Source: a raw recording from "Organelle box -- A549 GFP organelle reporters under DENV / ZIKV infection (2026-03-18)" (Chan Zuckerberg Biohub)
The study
Live A549 human lung adenocarcinoma cells, each well carrying one GFP-tagged organelle marker, were imaged in 3D every 6 hours on a spinning-disk confocal under four conditions: two uninfected replicate wells, one with dengue virus and one with Zika virus. The collection allows organelles and cell shape to be compared with and without infection.

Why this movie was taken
It is one field of uninfected control well A1; no virus was added. Left panel: GFP-tagged MAP4, a marker for microtubules, as the archive's maximum projection, which may not span the cells' whole depth. Right panel: label-free phase of the same field, one plane, reconstructed from brightfield. Scale 0.353 µm per pixel. There are only 4 frames, at 0, 6, 12 and 18 h after the first, so cells can move, divide or detach unseen between frames. Fluorescence is reduced in size and shown with gamma 0.7 at a fixed contrast shared with the other movies of this marker; the brightest parts can saturate. Bleaching, drift and focus were not corrected. There is no nuclear or infection channel. The field was not chosen for what it shows, and fields of one well may overlap.

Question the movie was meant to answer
Without virus, how do the MAP4 signal, cell shape and cell coverage of the field compare across the four time points?

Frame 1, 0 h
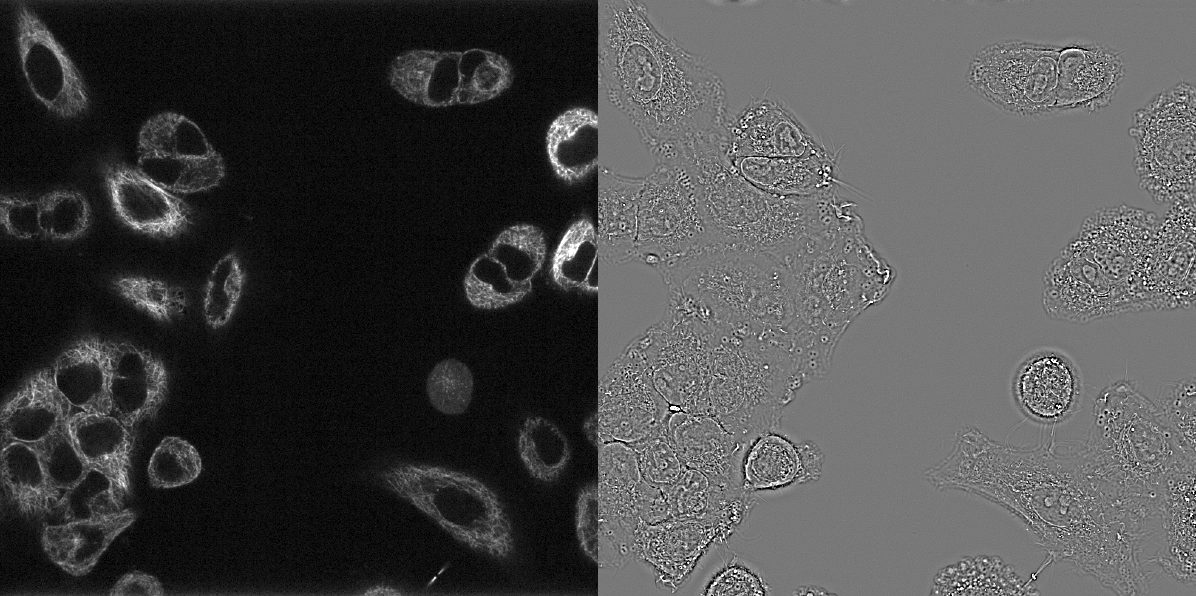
A549 cells are epithelial-like lung cancer cells that spread, migrate and divide, and their microtubules support cell shape, organelle transport and, in mitosis, the spindle. MAP4 binds along microtubules and stabilises them, so its GFP tag reports the MAP4-bound array rather than all tubulin. With no virus added, this field tests how much the array, cell shape and coverage change through growth and culture alone.

Most cells are in interphase: MAP4 filaments weave around dark nuclei, which exclude the protein, and run lengthwise in elongated cells. Signal differs between neighbours, probably through uneven expression. Cells on the left form a cohesive sheet with a ruffled edge facing open substrate, while smaller groups occupy the right; cells cover a little over half the field, leaving ample room to spread. In phase, the sheet reaches well beyond the MAP4 signal, so thin lamellae are probably poor in MAP4 or lie outside the projected depth.

Several tightly apposed pairs may be recent daughters. Near the lower edge, a thin connection between two cells carries two MAP4-rich segments in line, about 4 µm apart, and phase shows a dense bead in the dark gap between them. That is the layout of a midbody, where a dense Flemming body surrounds the interlocking ends of two microtubule bundles (PMC4284674), so these cells are probably sisters in late cytokinesis. One rounded cell, tethered by fine fibres, has mostly diffuse MAP4 with a central patch of specks, but neither long filaments nor a nuclear void. It could be in mitosis, but without a clear spindle, detachment, death or an off-centre focal depth remain possible.

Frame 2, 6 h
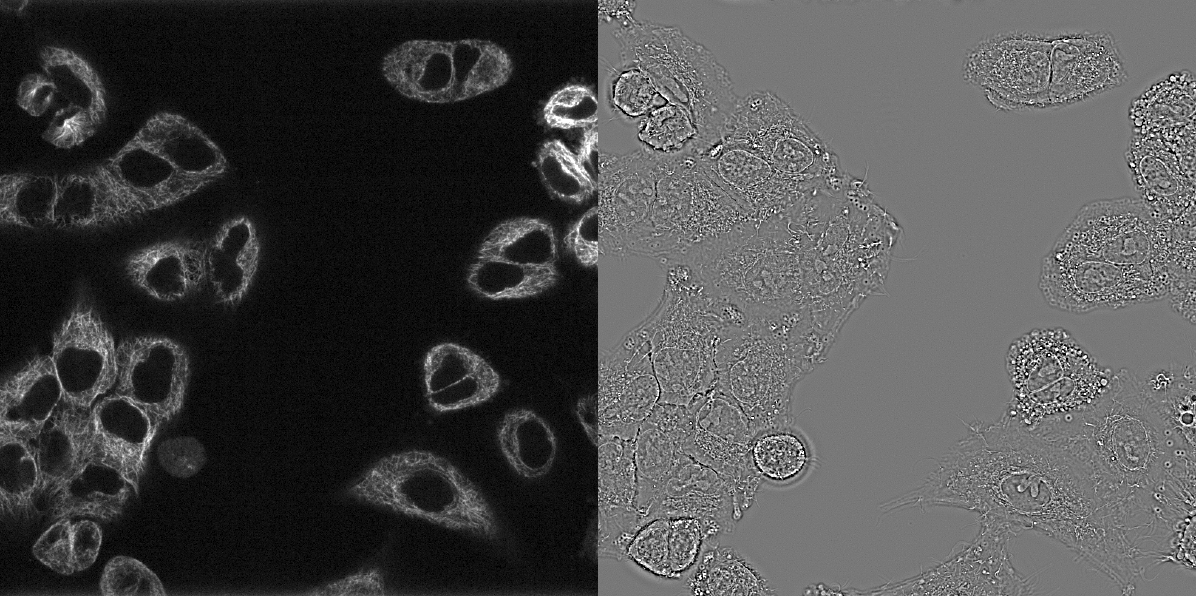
The uninfected population is proliferating while its microtubule arrays rebuild. Where the tethered round cell with diffuse MAP4 sat, two apposed cells now share a straight boundary, each with a nuclear void and a filament cage. This makes mitosis the likeliest reading of that earlier cell, with its daughters back in interphase within 6 h, though the division itself fell between frames. Beside the left sheet, another cell has rounded up, losing its filaments and nuclear void for faint, diffuse MAP4 with a few brighter central foci. By analogy it is probably in mitosis, when interphase arrays are dismantled; the foci could be spindle-pole microtubules. New compact pairs at the sheet's lower and upper ends may also be daughters, but their parents are uncertain.

Elsewhere cells remodel without rounding: the apposed pair at the sheet's upper edge has flattened, and one cluster cell sends a fan of MAP4 filaments toward a gap in the sheet. The sheet's free edge has barely advanced, so the open substrate remains, although cell cover rises slightly, to about 59% of the field. The midbody bridge near the lower edge is gone, consistent with abscission or retraction, and the compact granular cell on its lower side has given way to a flat, spread cell.

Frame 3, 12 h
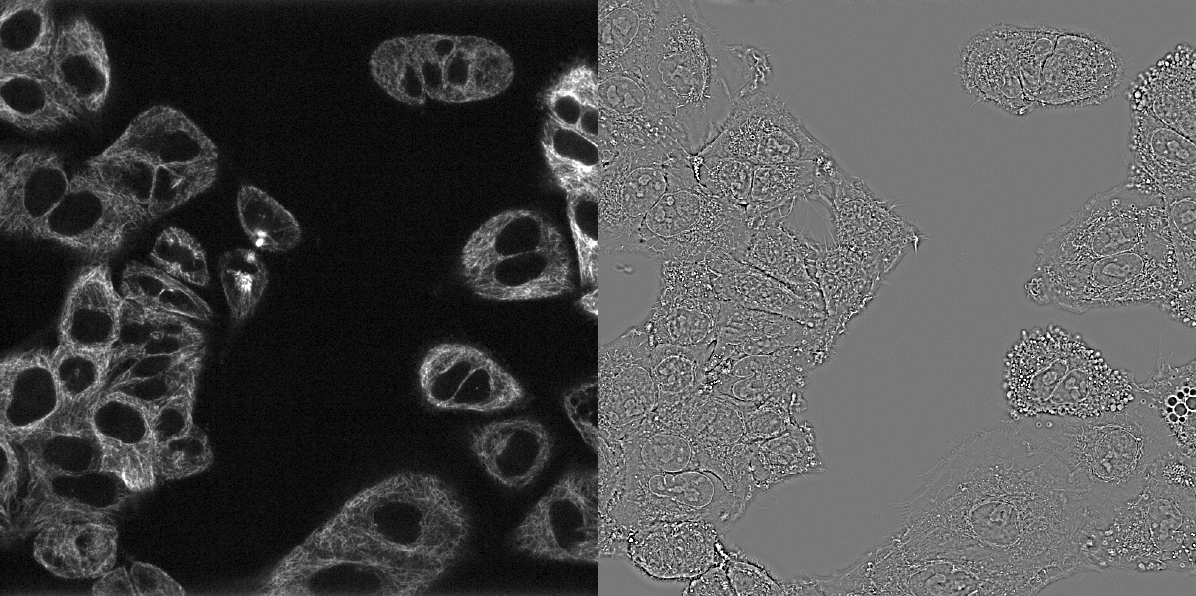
Division keeps adding cells to the uninfected sheet, and one pair is caught finishing it. At the free edge, two cells carry intense MAP4 foci facing each other across a narrow dark gap, the pattern expected of bundled microtubules flanking a midbody in late cytokinesis. Their parent was probably the edge cell with the lobed nucleus at 6 h. The rest of their arrays is sparse and mostly peripheral, so interphase microtubules are probably still regrowing. Just behind them, two narrow cells lie side by side where one stood, probably a second division. In phase a hole about 15 µm across, crossed by fine fibres, has opened between these pairs, probably because rounding cells pulled away from their neighbours.

Where the rounded cell with diffuse MAP4 sat, two small apposed cells now have nuclear voids and filaments, supporting the mitotic reading. At the sheet's upper edge, the pair with two nuclei now has three and a new straight boundary, suggesting another division. The compact upper-left pair has given way to flat, well-spread cells, as expected if daughters re-adhere.

MAP4-bright cells now crowd the stretch between the sheet's two bright groups, where phase had already shown cells with little MAP4 signal; the front advances only slightly. On the lower right, elongated cells have broadened, and their thin leading edge now meets the left sheet along the lower border. Extra dark voids in the upper-right pair could be nuclear lobes, added nuclei or vacuoles.

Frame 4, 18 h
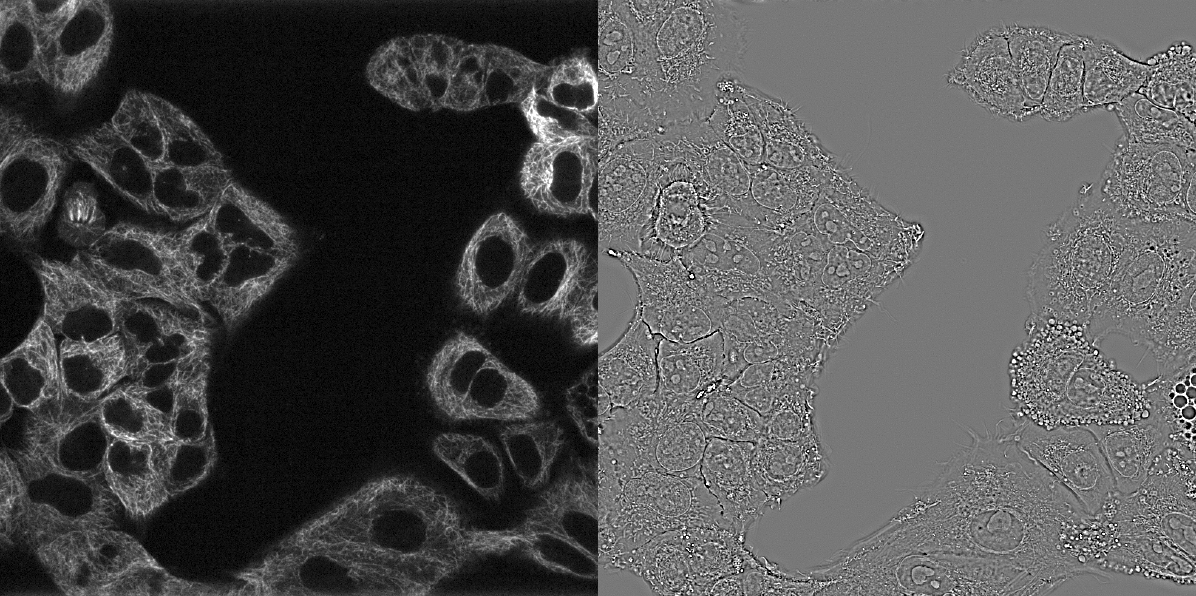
Division now shows its spindle: in the left sheet, a rounded cell has gathered MAP4 into parallel fibres, replacing the interphase filaments and nuclear void of one of two cells that shared a boundary there at 12 h. Its exact mitotic stage is unclear. Phase shows an organelle-poor zone among the fibres, with a band near each end about 9 µm apart; these could be chromosomes separating in anaphase, or the plate and pole of a metaphase half-spindle. At the free edge, the midbody foci are gone, the hole beside them has closed, and dense filament arrays surround the nuclear voids, as expected if the daughters finished abscission, regrew their microtubules and spread again.

On the right, the filament cages and nuclei of two closely apposed cells have drawn apart, though phase shows thin cytoplasm still filling the space between them, and a single cell below has probably divided, since two cells with a straight boundary occupy its place. The upper pair now shows several boundaries in phase, which favours added cells over nuclear lobes or vacuoles, and it has stretched into contact with the neighbouring group.

Uninfected cells thus keep robust MAP4 arrays while the islands grow and join, covering about 70% of the field. The left sheet's tip barely advances, so the central gap stays open.

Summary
MAP4 binds and stabilises microtubules, so its GFP tag follows the array that shapes each A549 cell, dismantled for mitosis and rebuilt in the daughters. At 0 h most cells held interphase filament cages around nuclear voids, one rounded cell had mostly diffuse MAP4, and two cells were still joined by a midbody bridge. By 6 h two apposed cells with rebuilt cages occupied the rounded cell's place, and a second rounded cell had appeared beside the left sheet. At 12 h small apposed cells lay where that one had been, and a pair at the sheet's edge carried facing MAP4 foci, probably bundles flanking a midbody, next to a hole that had opened in the sheet. At 18 h the foci and hole had gone, filaments filled the edge cells, and a rounded cell in the sheet showed spindle-like fibres. Meanwhile cells flattened, MAP4-bright cells filled stretches of the sheet that had shown little signal, and the islands joined, along the lower edge by 12 h and at the upper right by 18 h. The sheet's front advanced little and the right-hand islands gained about two thirds of the new area, so growth and spreading near existing cells probably account for most of the added coverage.

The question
The movie answers this partly. Interphase MAP4 arrays stay filamentous at all four times, and the clear losses of structure are confined to rounded or dividing cells (0, 6, 12 and 18 h). Cell shape shifts from compact pairs and isolated cells toward packed, spread groups, most clearly between 6 and 18 h. Cell cover in phase rises from about 54% to 59, 65 and 69% of the field, though a large central gap remains at 18 h; a second field of this well and one from the replicate well rise similarly, to about 65%. No widespread rounding or detachment is seen. The area with clear MAP4 signal about doubles, faster than cell cover, so more of each cell shows signal as cells divide and spread; focal depth could contribute. Typical brightness and filament sharpness within that area change little, but per-cell MAP4 cannot be judged without correction for bleaching or focus. One field, four frames and movement across the borders prevent division rates or infection comparisons.

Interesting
1. The right-hand pair formed by 6 h stays crowded with peripheral granules through 18 h while keeping its filament cage; similar granular cells occur elsewhere here and in another uninfected field. A different cell at the right border holds large round bodies, first glimpsed at 6 h and clustered at 12 and 18 h, and MAP4 filaments pass around them, so they lie inside the cell. They could be lipid droplets, lamellar bodies or vacuoles; the smaller granules could also be blebs. Persistence makes rapid apoptosis unlikely; identity is uncertain. Test with lipid and lysosome dyes plus a caspase reporter.

2. Several edge and upper-island cells show lobed or multiple MAP4-free voids at 12 and 18 h, as do cells in another field of this well. At the edge at 18 h, phase outlines with nucleoli fit lobed nuclei; in the upper island, new boundaries favour crowded small cells. Binucleation after failed cytokinesis remains possible; confidence is low. Test with DNA and membrane labels imaged every few minutes.

3. Rounded cells at 0 and 6 h have mostly diffuse MAP4 with central specks, unlike the spindle at 18 h, and faint rounded cells like them recur in another field of this well. In other cells, mitotic phosphorylation weakens MAP4's microtubule binding (PMC12830715), so this may reflect stage, though a thin projected slab crossing a tall, round cell away from its spindle could also explain it. Confidence is moderate. Test with tubulin and DNA co-imaging through the full depth, and phosphosite mutants.

